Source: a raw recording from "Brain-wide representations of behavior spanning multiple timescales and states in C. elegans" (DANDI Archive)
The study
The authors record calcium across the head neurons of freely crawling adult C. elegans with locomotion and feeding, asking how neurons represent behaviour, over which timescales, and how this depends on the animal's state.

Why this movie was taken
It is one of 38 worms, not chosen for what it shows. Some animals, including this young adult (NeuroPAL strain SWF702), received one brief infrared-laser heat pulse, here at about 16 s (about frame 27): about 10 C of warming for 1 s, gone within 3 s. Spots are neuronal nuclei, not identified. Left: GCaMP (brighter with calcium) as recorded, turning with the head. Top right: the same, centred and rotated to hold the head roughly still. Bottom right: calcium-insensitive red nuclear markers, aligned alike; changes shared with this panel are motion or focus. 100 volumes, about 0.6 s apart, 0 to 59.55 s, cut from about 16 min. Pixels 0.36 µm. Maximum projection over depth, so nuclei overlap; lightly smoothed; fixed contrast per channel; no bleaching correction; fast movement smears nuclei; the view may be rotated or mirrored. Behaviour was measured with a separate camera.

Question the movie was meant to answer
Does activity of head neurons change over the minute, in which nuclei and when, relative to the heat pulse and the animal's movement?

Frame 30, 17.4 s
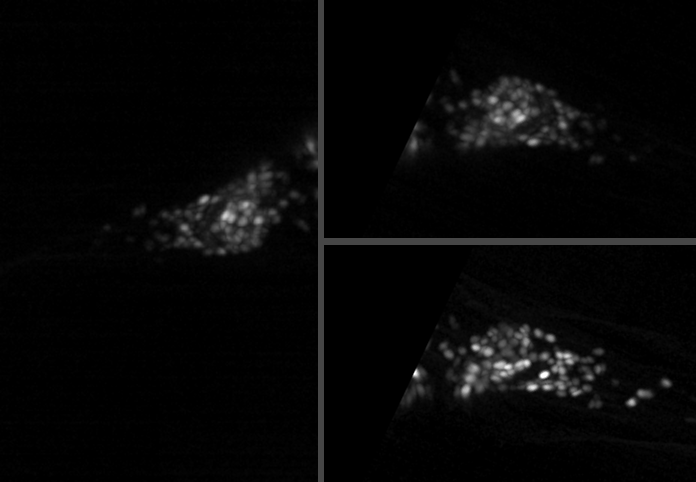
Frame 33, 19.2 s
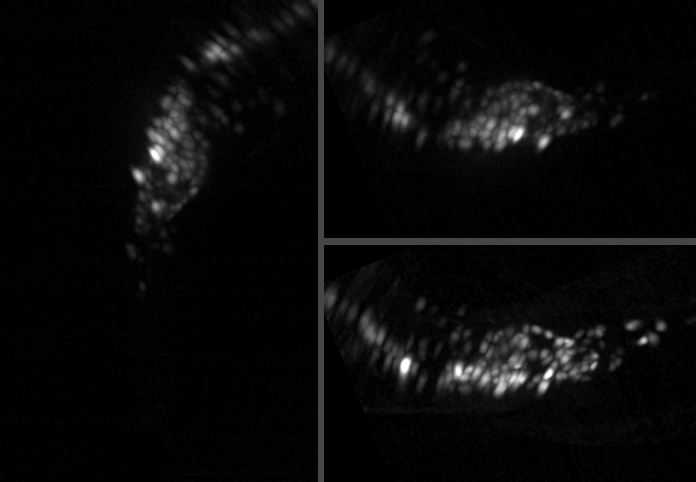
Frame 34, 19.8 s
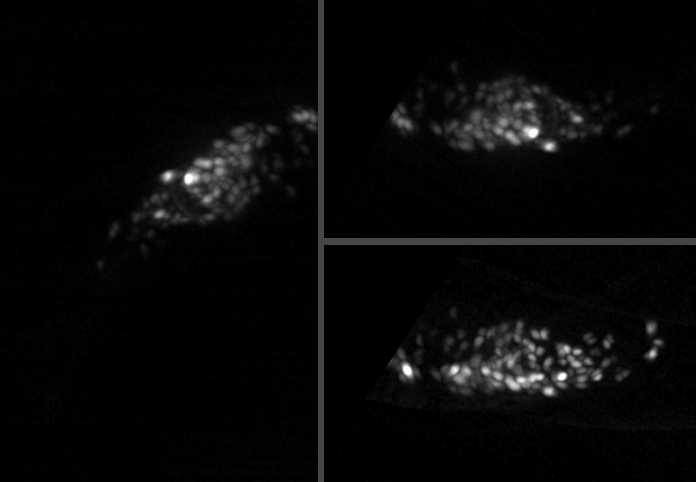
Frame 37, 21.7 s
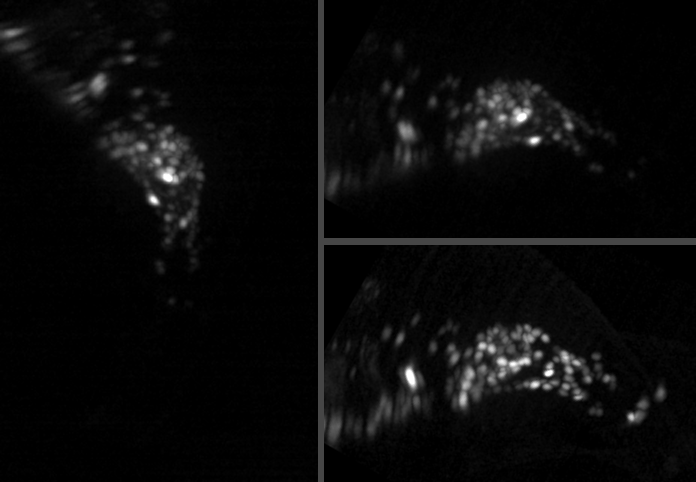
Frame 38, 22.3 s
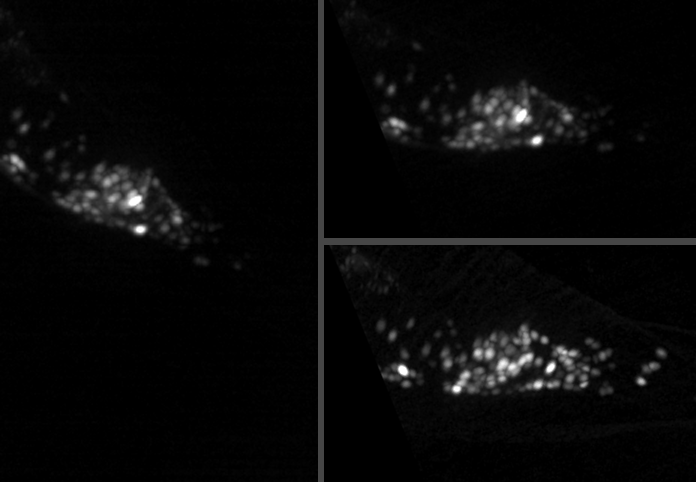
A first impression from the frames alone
A neuron that ramps through backing, fades slowly, and scales with the length or vigour of the reversal. Seen: this cell is dim but visible before the pulse. It climbs from about 18 s to roughly twice its 17.4 s level by about 22 s, stays bright to the end of the 16.2-25.3 s reversal, then fades over about 10 s. In the spontaneous 36.7-41.5 s reversal it rises again, to a lower peak. In the 51.2-53.6 s reversal it barely changes. Red at its site stays nearly level. Known: command neurons such as AVA are usually active throughout backing, and slow nuclear GCaMP can turn a step into a ramp. Inference: the cell may integrate reversal duration or drive, which would make it a candidate for deciding what follows the reversal, such as how sharply the worm turns. Only three complete events support this.

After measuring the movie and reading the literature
A neuron brightens steadily while the worm reverses
In one worm, a head neuron brightened progressively during each of three complete backward crawls, most in the longest, and then faded over several seconds; similar ramping is already published for a known neuron class, and this cell's identity and role are untested.

The tests that would settle the claim could not be run: naming the cell from NeuroPAL, regressing its peak on reversal duration, speed and turn angle over the full 16 minutes, and removing a measured indicator response. What follows rests on one cell in one worm and three complete reversals.

While this worm backs up, a nucleus at the lower, probably ventral, edge of its head ganglion grows steadily brighter, and after the reversal it fades over several seconds. It rose in 3 of 3 complete reversals. Divided by red, it went from 0.50 to 1.13 in the 9 s reversal, 0.63 to 0.94 in the 5 s one and 0.54 to 0.64 in the 2.4 s one. Mean red changes by about 10%.

Could the picture have made this? The display clips the core late in the first reversal, but the unclipped rim still rises to the end. The depth projection may merge neighbours or the left and right partners, which could add to the level but would hardly repeat the ramp with red nearly flat. Rigid alignment and smearing affect single frames. The one-minute excerpt limits the number of events and allowed the animal's history before it to be only inferred.

A reversal signal with a leak of about 8.5 s explains 88% of the variance, against 64% or less for a 3 s blur, and more than any of 16 time shifts. Against this reading, backward speed fits slightly better, a nearly linear rise fits better again, and the short third reversal is overpredicted. Another window in the worm darkened quickly at the first reversal but slowly at the second, so an indicator effect is less likely but not excluded. Heat is not required.

A ventral-edge cell in 1 of 5 other worms has a ratio that follows reversals (R2 0.88, tau 9.9 s). It may be another neuron, 28 frames were dropped, and its red signal falls during reversals, which inflates the ratio; frames of similar red still differ in the expected direction. The remaining four worms were inspected but not measured.

Seen: a ramp, a slow fade and an ordering by reversal length. Not tested: cause, mechanism, identity and any effect on the next turn.

The nearest paper I opened, PMC13246447, from the same laboratory, already reports that SAAV neurons ramp in reversals and help predict the coming turn. It takes a decay timescale per neuron from the source paper, which I could not open. This is a further example of a known kind.

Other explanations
1. Step-like neuron blurred by the nuclear indicator, about 20%. Against: tau of 3 s or less gives R2 0.64 or less; rim 0.72 at 4 s. In the same worm the maximum of a window over a forward-active cell falls 1173, 653, 385 in f27, 30, 33, so the indicator can drop faster. For: that window holds other cells, reads 861 and 858 in f31-32, was clipped earlier, and returned to 749 by f37; its second fall (f61-69) was slow (1028 to 614); nuclear clearance may differ by cell; no measured kernel.
2. Backward speed or vigour in place of duration: equally good (R2 0.884 versus 0.878). Not separable with three events; a variant of the main reading.
3. Heat response, under 5%: also rises in the reversals at 36.7 and 51.2 s.
4. Motion, focus, overlap, under 5% for the main worm: red nearly level while GCaMP doubles. More serious for the second worm, where red falls in reversals.
5. Head-bend coding as an addition, about 15%: rate of change versus crude head angle 0.55 (13 frames) and 0.54 (8 frames) in reversals 1 and 2, -0.18 forward, -0.29 over all frames; level versus angle -0.32, -0.40 in reversals. Inconclusive.
6. Clipping explains part of the plateau, not the ramp.

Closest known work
Nearest, opened: PMC13246447 (Kramer et al. 2026, same laboratory, nuclear GCaMP7f with NeuroPAL). Same: 'The ramping of SAAV during reversals'; SAA oscillations grow through reversals; SAAV is higher before ventral turns and helps predict turn direction; silencing SAA changes reversal ending and turn angle. Differs: cells identified, hundreds of reversals; the passages read give no peak-versus-duration relation; SAA also oscillates with head bends and falls as the turn begins. Left as new here: only a rough ordering of peak with duration and a 6-9 s fade, in one unidentified cell.
PMC8570696 (opened, passages): RIM is active in reversals and lengthens them; no ramp seen in those passages.
PMC13277833 (opened, passages): AVH and PVQ integrate aversive stimuli over minutes; a different quantity and timescale.
PMC8439659, PMC7014571 (search abstracts only): background.
PMC10836760 (source): could not be opened.

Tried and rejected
A pixelwise correlation with leaky reversal shows the edge cell strongly in the main movie but is blurred in other worms. The bright central cell is clipped, so it cannot serve as a step-like comparison. A red-normalised ratio for the forward-active control cell was discarded because the formula changed between segments; raw window maxima replaced it, with the limits listed under rivals. The rise tau of the two-constant fit was unbounded; it means a nearly linear rise. Edge cells in rec_16049390 and rec_16049363 were not used as homologues because that edge seems dorsal (inference). One guessed paper id was unrelated. No further measurement was run for this revision; only numbers already printed were re-read.

